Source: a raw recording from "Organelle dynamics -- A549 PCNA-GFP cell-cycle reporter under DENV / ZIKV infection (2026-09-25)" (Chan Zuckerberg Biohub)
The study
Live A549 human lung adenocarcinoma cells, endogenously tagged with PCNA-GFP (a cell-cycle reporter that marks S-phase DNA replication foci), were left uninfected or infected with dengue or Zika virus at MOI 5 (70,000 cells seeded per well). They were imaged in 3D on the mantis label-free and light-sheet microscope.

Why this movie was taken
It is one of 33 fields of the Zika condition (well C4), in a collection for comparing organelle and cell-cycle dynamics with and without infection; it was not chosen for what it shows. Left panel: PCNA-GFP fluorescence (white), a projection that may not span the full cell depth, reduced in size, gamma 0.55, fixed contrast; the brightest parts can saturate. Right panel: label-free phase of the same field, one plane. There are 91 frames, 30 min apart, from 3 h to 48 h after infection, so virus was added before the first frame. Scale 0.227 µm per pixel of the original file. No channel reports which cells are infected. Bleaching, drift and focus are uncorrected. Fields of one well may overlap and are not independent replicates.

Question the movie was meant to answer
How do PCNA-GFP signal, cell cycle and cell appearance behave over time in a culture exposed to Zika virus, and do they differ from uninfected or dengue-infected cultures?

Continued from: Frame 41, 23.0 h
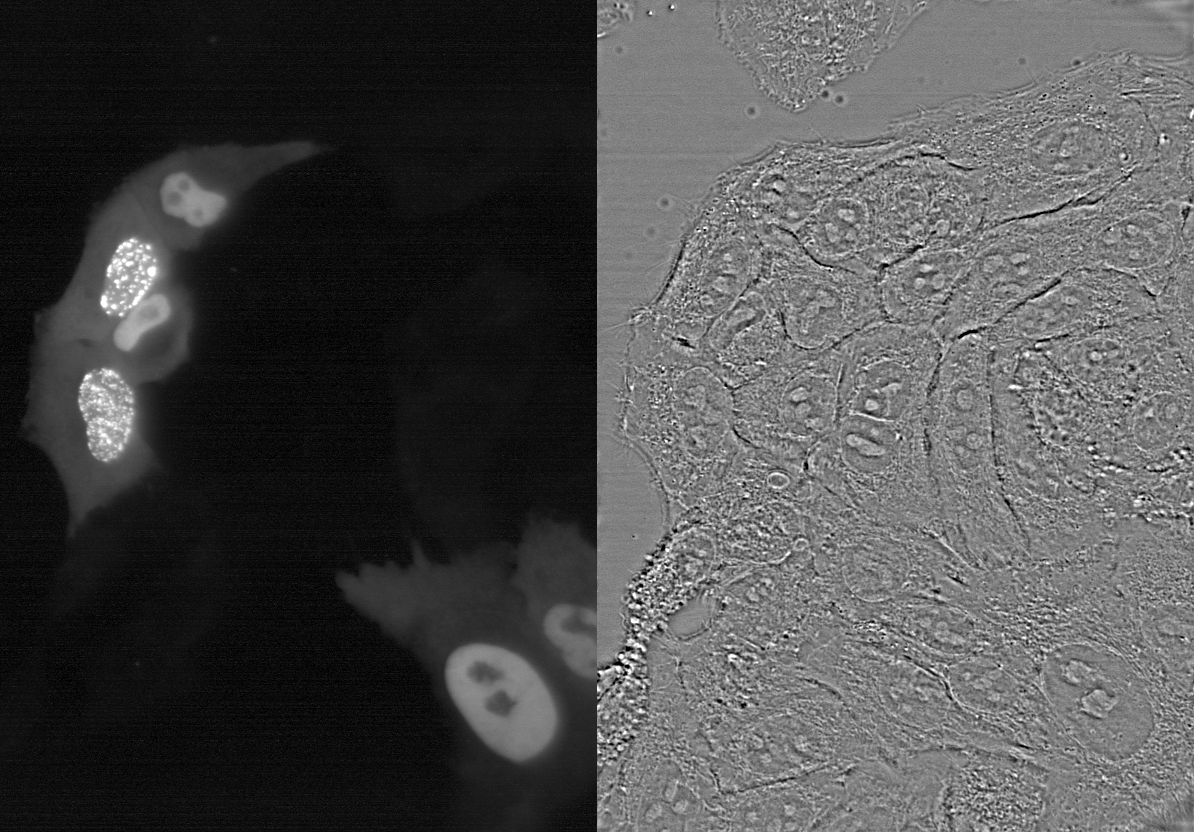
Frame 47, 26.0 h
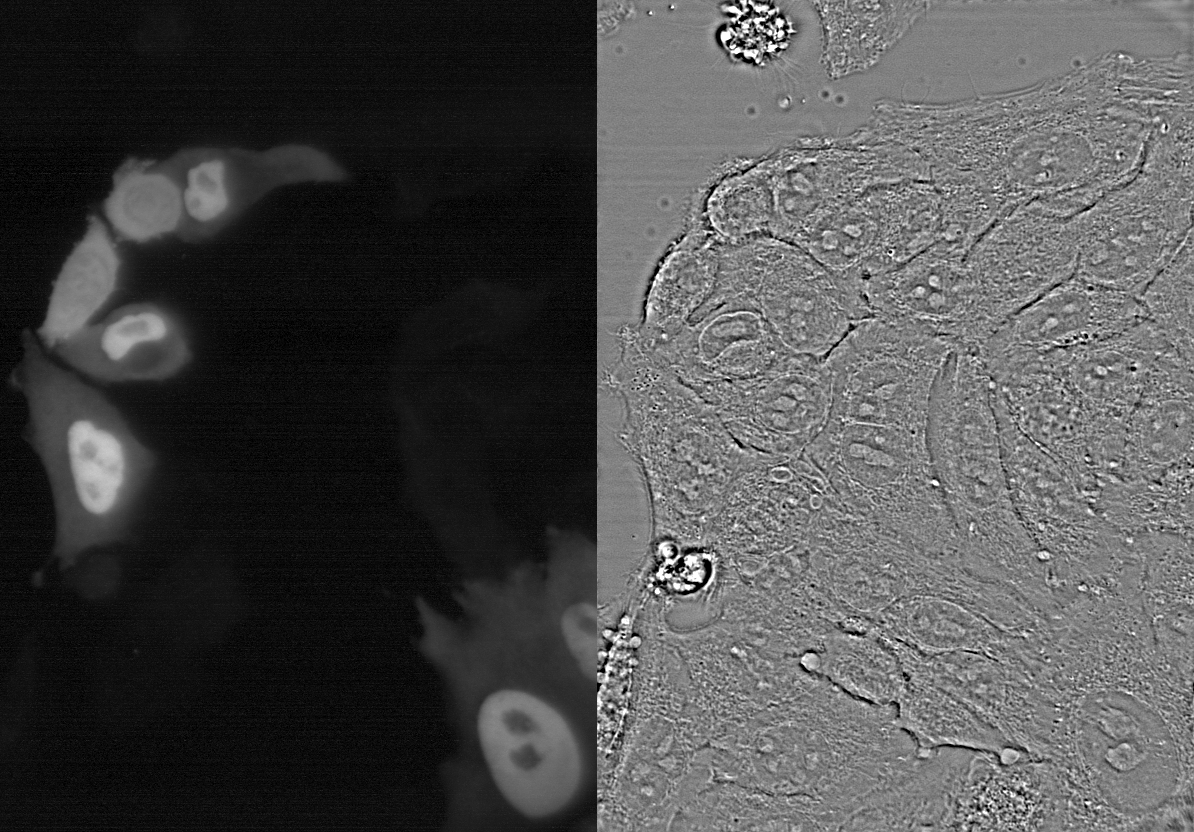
The upper replicating daughter completes S phase, passes through G2 and divides, so a full cell cycle fits entirely within the Zika exposure. Its PCNA foci collapse to a diffuse nucleus with a residual rim spot by 23.5 h, about 11 h after S began. It divides by 25.5 h, after roughly 2 h in G2 and 20 h after its own birth. Its two round daughters are spreading by 26 h, but PCNA still fills them with little nuclear enrichment, so import has barely resumed. The lobed sister reduces to scattered late foci at 24 h and is smooth by 24.5 h; it is now in G2. The later-born pair remain unreplicating, one with its nucleus curved around the PCNA-poor body.

The central cell has spent 13 h without dividing, and its nuclear PCNA has fallen to about half its level at 16.5 h, more than in its smooth neighbour, although the nucleus stays large. Bleaching and focus may contribute, but the fall suggests withdrawal from the cycle rather than a G2 about to end.

Death now looks likely in some GFP-dim cells: from 23.5 h the granular edge collapses into a refractile, blebbed mass that stays rounded and shrinks. A similar mass lies outside the island. Viral cytopathy could cause this, but so could infection-independent apoptosis.

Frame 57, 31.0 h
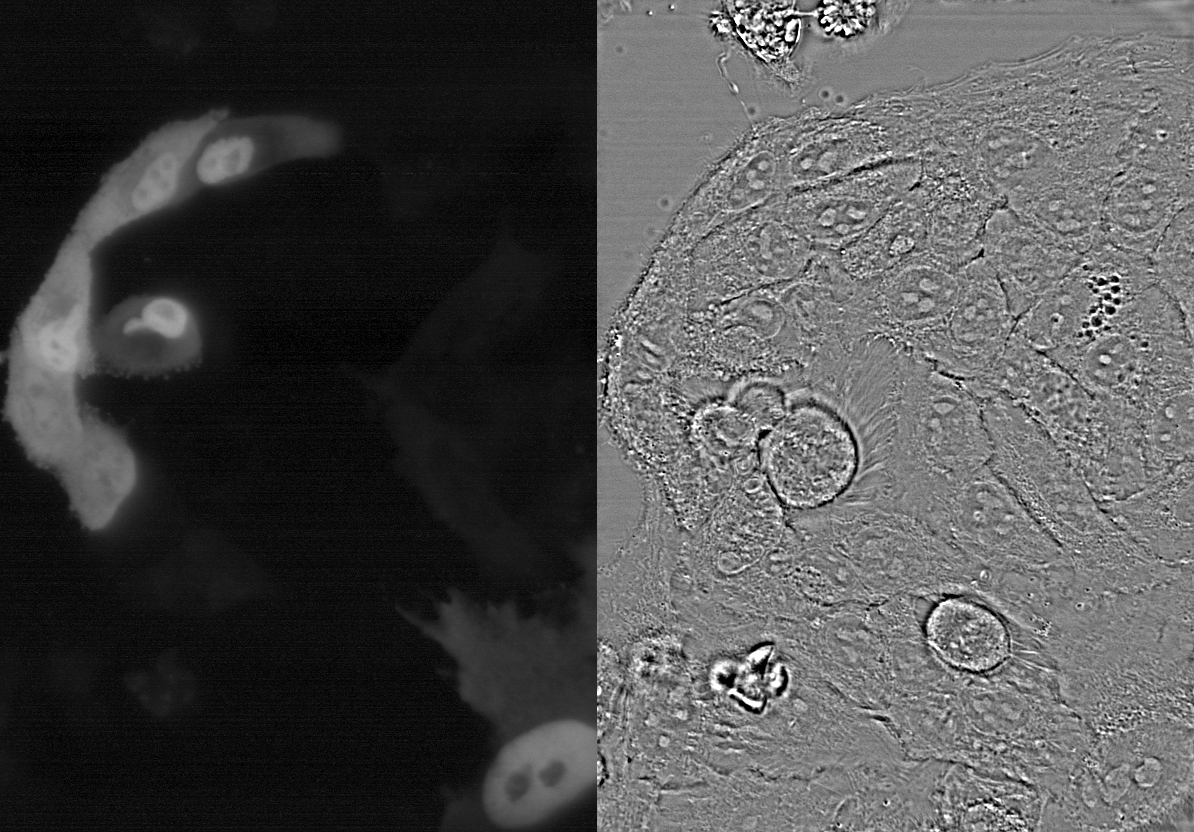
The lobed daughter completes its own cycle, so both first-born sisters have now divided under Zika exposure. After about 2.5 h in G2 it rounds with a midline band at 27 h, probably the metaphase plate, and is two cells at 27.5 h, a cycle of about 22 h. Its daughters spread by 28.5 h, but their nuclei remain only weakly enriched in PCNA at 31 h. The earlier newborn pair shows clearer nuclei and nucleolar voids by 28.5 h.

The later-born siblings stay without foci about 24 h after birth, and the central cell remains undivided after 18 h. In the sibling with the PCNA-poor body, the nucleus curves further around it and pinches by 31 h. One-sided clusters of Zika replication vesicles are common in A549 cells at this stage [PMC13288479], but infection of this cell is not shown and natural lobing could contribute.

GFP-dim cells still round and respread, and two more are round at 31 h. A second cell inside the island collapses into a blebbed mass by 26.5 h and does not recover. Another accumulates dark droplets or vacuoles from 27 h; uninfected fields of this collection form similar clusters, so these are no sign of virus.

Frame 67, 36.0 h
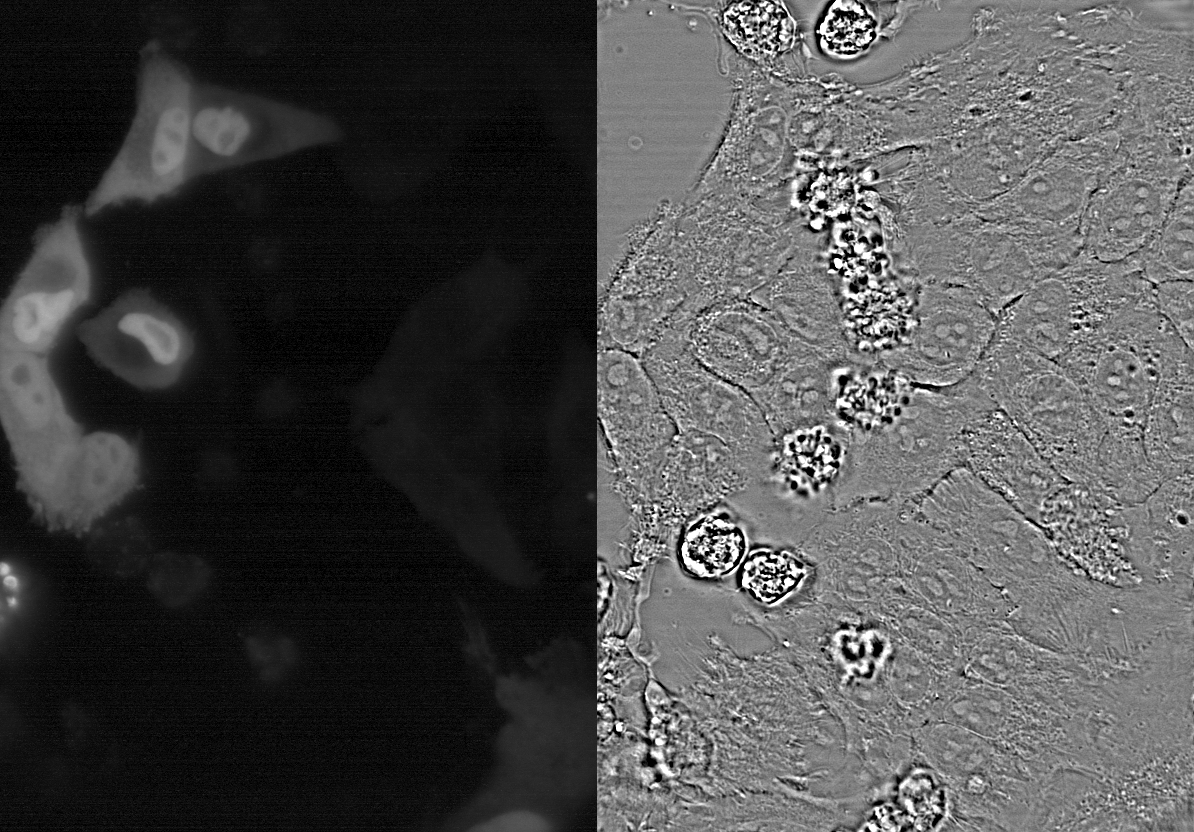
Cell death now spreads through the GFP-dim part of the island, while division continues beside it. The round cells at 31 h flatten by 32 h; two more round at 32.5 and 33 h and are probably four daughters at 33.5 h. From 33 h, however, several neighbours collapse into refractile, blebbed masses that do not respread, and by 36 h a chain of them crosses the island. Sustained blebbing over hours favours apoptosis, with actomyosin contraction tearing up the cortex. Zika can trigger apoptosis, yet A549 cells with intact RIG-I resisted it at low dose [PMC7349056], so virus is a plausible but unproved cause. Bright PCNA-GFP globules at the island's margin probably belong to a dying reporter cell.

The surviving reporter cells within view show no replication foci; the central cell is still undivided as it leaves view at about 35.5 h. The lobed daughter's progeny show nucleolar voids, but 8.5 h after birth their nuclear PCNA is only about 1.0 to 1.2 times the cytoplasmic signal, against about 2 in their parents' generation by 5 h: a slow or incomplete G1 rebuild. The pinched nucleus smooths into a bean, and a margin cell's nucleus now also sits against a PCNA-poor zone. The vacuolated cell's droplets shrink and scatter without death.

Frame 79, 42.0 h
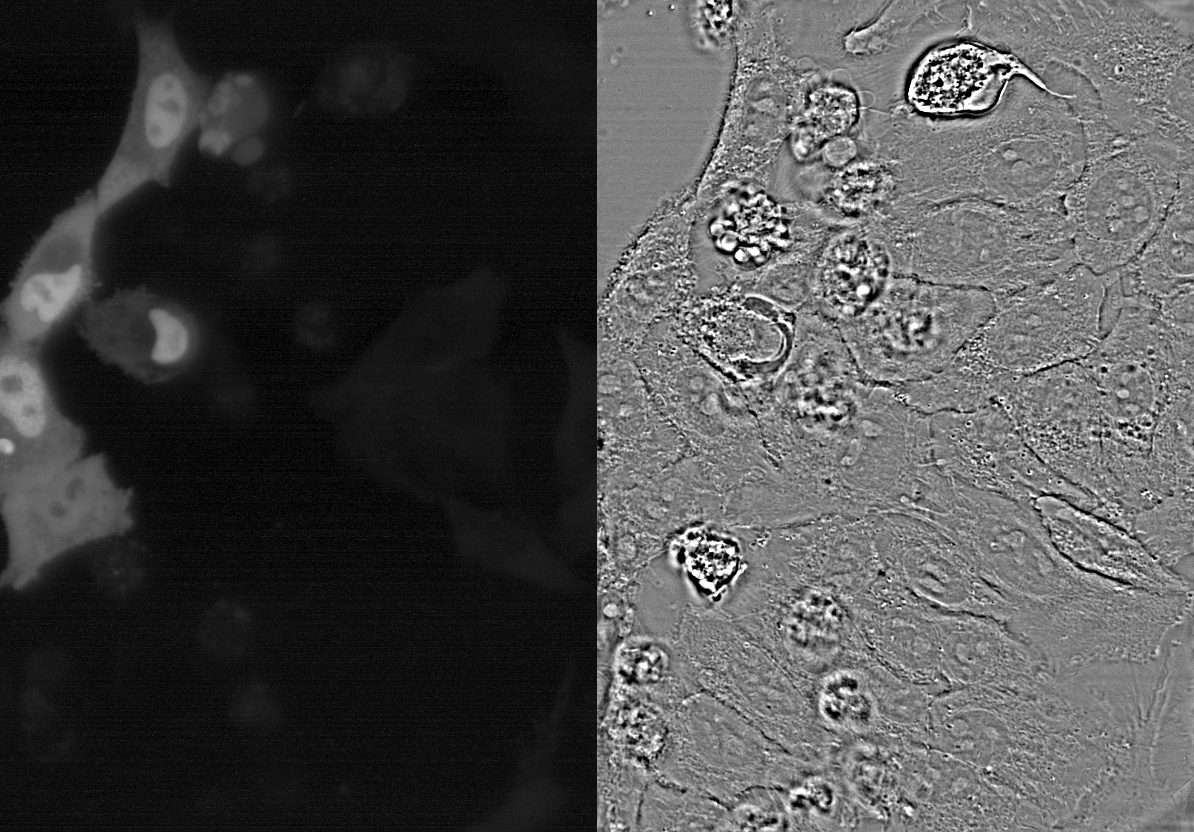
One margin cell starts copying its genome while a nearby reporter cell dies, so infection-era stress still has not stopped S-phase entry across the culture. The margin nucleus, smooth at 36 h, shows bright PCNA foci around its nucleoli by 37 h and keeps them through 42 h as they become finer, fitting a G1-to-S switch and continuing replication. It is one of the lobed cell's daughters, so its G1 lasted about 9.5 h.

In the upper reporter pair, the cell with the long process is intact at 39 h and by 39.5 h has collapsed into blebs and PCNA-filled globules, which persist and suggest apoptosis. It is one of the two later-born siblings, dying about 33 h after birth without ever showing replication foci; its touching partner, born at 25.5 h, stays intact.

The other later-born sibling, with the bean-shaped nucleus, compacts that nucleus into a crescent around the PCNA-poor body, now sharply bounded in phase by 41 to 42 h, as the cytoplasm becomes mottled. This keeps a Zika compartment plausible, but infection of the cell is not shown.

GFP-dim cells keep dying: new blebbed masses appear, older ones remain rounded, and the surrounding epithelial sheet stays spread. Without infection labelling, virus remains only a probable cause.

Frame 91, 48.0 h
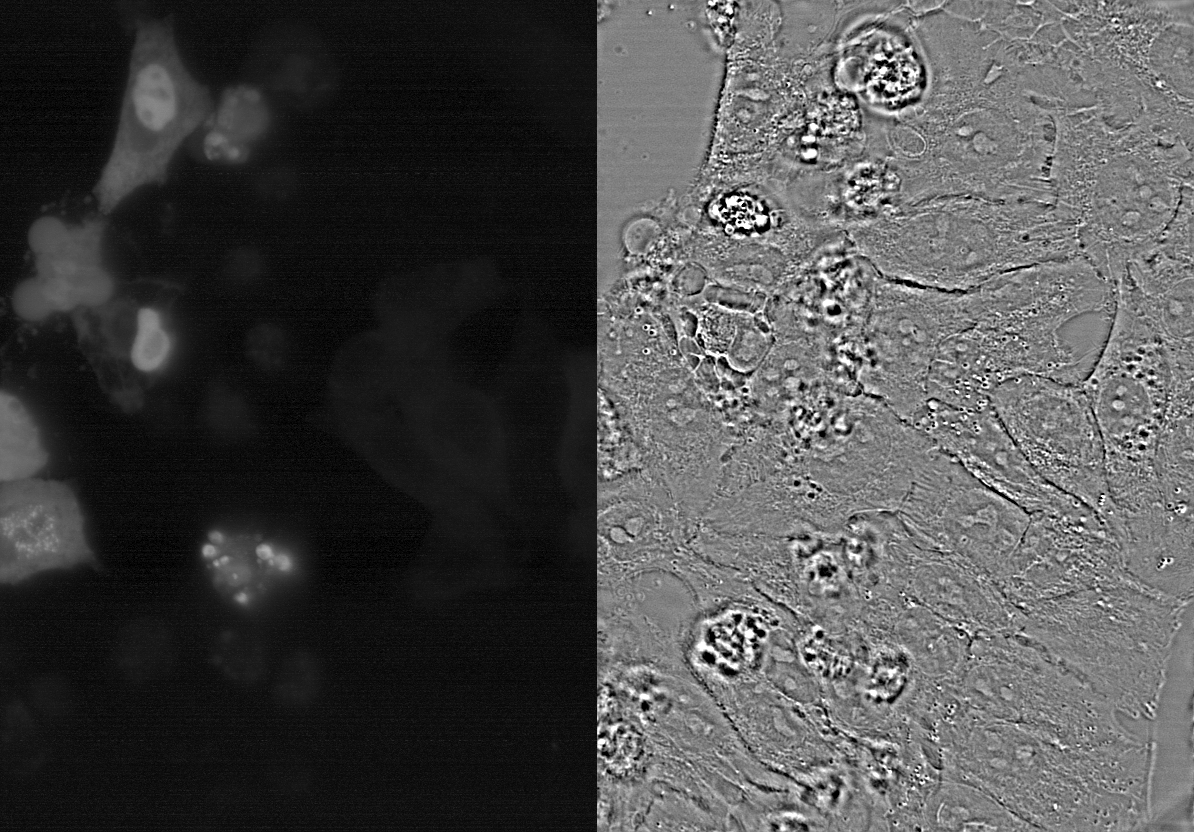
Death reaches the margin reporter cells while replication and division persist beside them. The cell with its nucleus against a PCNA-poor zone retracts from about 44 h, leaving fibres, and its nucleus brightens and compacts by 45 h. From 45.5 h PCNA spreads into the cytoplasm, and by 46.5 h the cell has ballooned into smooth lobes with no distinct nucleus. Nuclear retention has probably failed, but PCNA stays inside, so the surface is not fully ruptured. The replicating neighbour, still granular at 44.5 h, also collapses into blebs and globules by 45 h, apparently without finishing S phase. A detached cluster of PCNA-rich bodies nearby from 45.5 h is probably apoptotic debris of uncertain origin.

The crescent-nucleus cell fills with vacuoles as its cytoplasmic PCNA fades and its nucleus becomes oval. In other work Zika causes ER-derived vacuolation and paraptosis-like death [PMC6971992]; this fits, but cannot be assigned without an infection marker.

The lower margin cell, smooth through 47 h, gains many fine foci by 48 h, about 20 h after birth; this is consistent with early S phase but rests on the last frame. A GFP-dim cell rounds at 44 h, is two cells at 44.5 h and respreads by 46 h. Susceptibility or infection timing therefore seems to differ between cells.

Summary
PCNA clamps gather at active replication sites and disperse when copying ends, so individual cells report their passage through S phase. A549 cells in this Zika-exposed island cycle out of step throughout. Two touching cells finish replication by 4.5 h and divide, one by 5.5 h and one by 6.5 h, giving two sister pairs. Two other reporter cells complete S phases of about 10 to 11 h; one enters mitosis by 17 h, while the other stays undivided for about 22 h until it leaves view. Both first-born sisters start replicating, at 12.5 and 14 h, and divide by 25.5 and 27.5 h. Neither of the later-born sisters ever shows foci: one collapses by 39.5 h, and the other vacuolates around a bent nucleus. Death becomes likely in GFP-dim cells from 23.5 h and spreads from 33 h, mostly as persistent blebbed masses. Reporter cells followed here die from 39.5 h, by blebbing or ballooning, after one at the margin at about 35 h. Even so, one cell gains replication foci at 48 h, and much of the sheet remains spread.

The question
This movie answers the first half partly. PCNA foci form and clear in normal order, complete cycles of about 20 to 22 h fit within exposure (5.5 to 27.5 h), and S-phase entry continues at 37 and 48 h. There is therefore no uniform cell-cycle block. Appearance changes mainly late: a PCNA-poor body beside one nucleus from 17 to 18 h, then widespread blebbing, ballooning and vacuolation from 33 to 48 h. This timing is compatible with Zika cytopathy, but no infection marker links any death or delay to virus, and few reporter cells are followed. The movie itself contains no comparison. Three uninfected fields of the same collection, sampled to 48 h, kept dividing and showed no persistent chains of blebbed masses, although they did form dark vacuole clusters; a dengue field showed blebbed death from about 16 h and a second Zika field by 30 h. That supports an infection-related rise in death, but with one well per condition it is not a measured difference, and no cell-cycle difference can be claimed.

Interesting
1. One non-replicating daughter's nucleus bends around a PCNA-poor, granular body from 17 to 18 h, and the cell is heavily vacuolated by 48 h. Zika replication vesicles cluster to one side of the nucleus in A549 cells by 24 h [PMC13288479], so the body could be a viral compartment leading to paraptosis-like death, or an unrelated organelle cluster or vacuole. Confidence in the sequence is high, in its cause low. Staining this cell for dsRNA, NS3 and ER markers, with electron microscopy, would distinguish them.

2. Fate follows sisterhood: both first-born sisters cycle, and neither later-born sister does. Inherited mitogen or damage signals such as p21, or infection of one mother before division, could explain it. Confidence in the lineage is high, but it is a single family. Lineage tracking with p21 and dsRNA staining, in infected and uninfected wells, would test it.

3. The central cell keeps a large, smooth nucleus for about 22 h after S phase, and its nuclear PCNA halves by 26 h. It may be arrested in G2, or have slipped into a tetraploid G1-like state. Confidence is high that it did not visibly divide, low on mechanism. A FUCCI or cyclin B1 reporter, with p21 and γH2AX staining, would test this, including in uninfected controls.

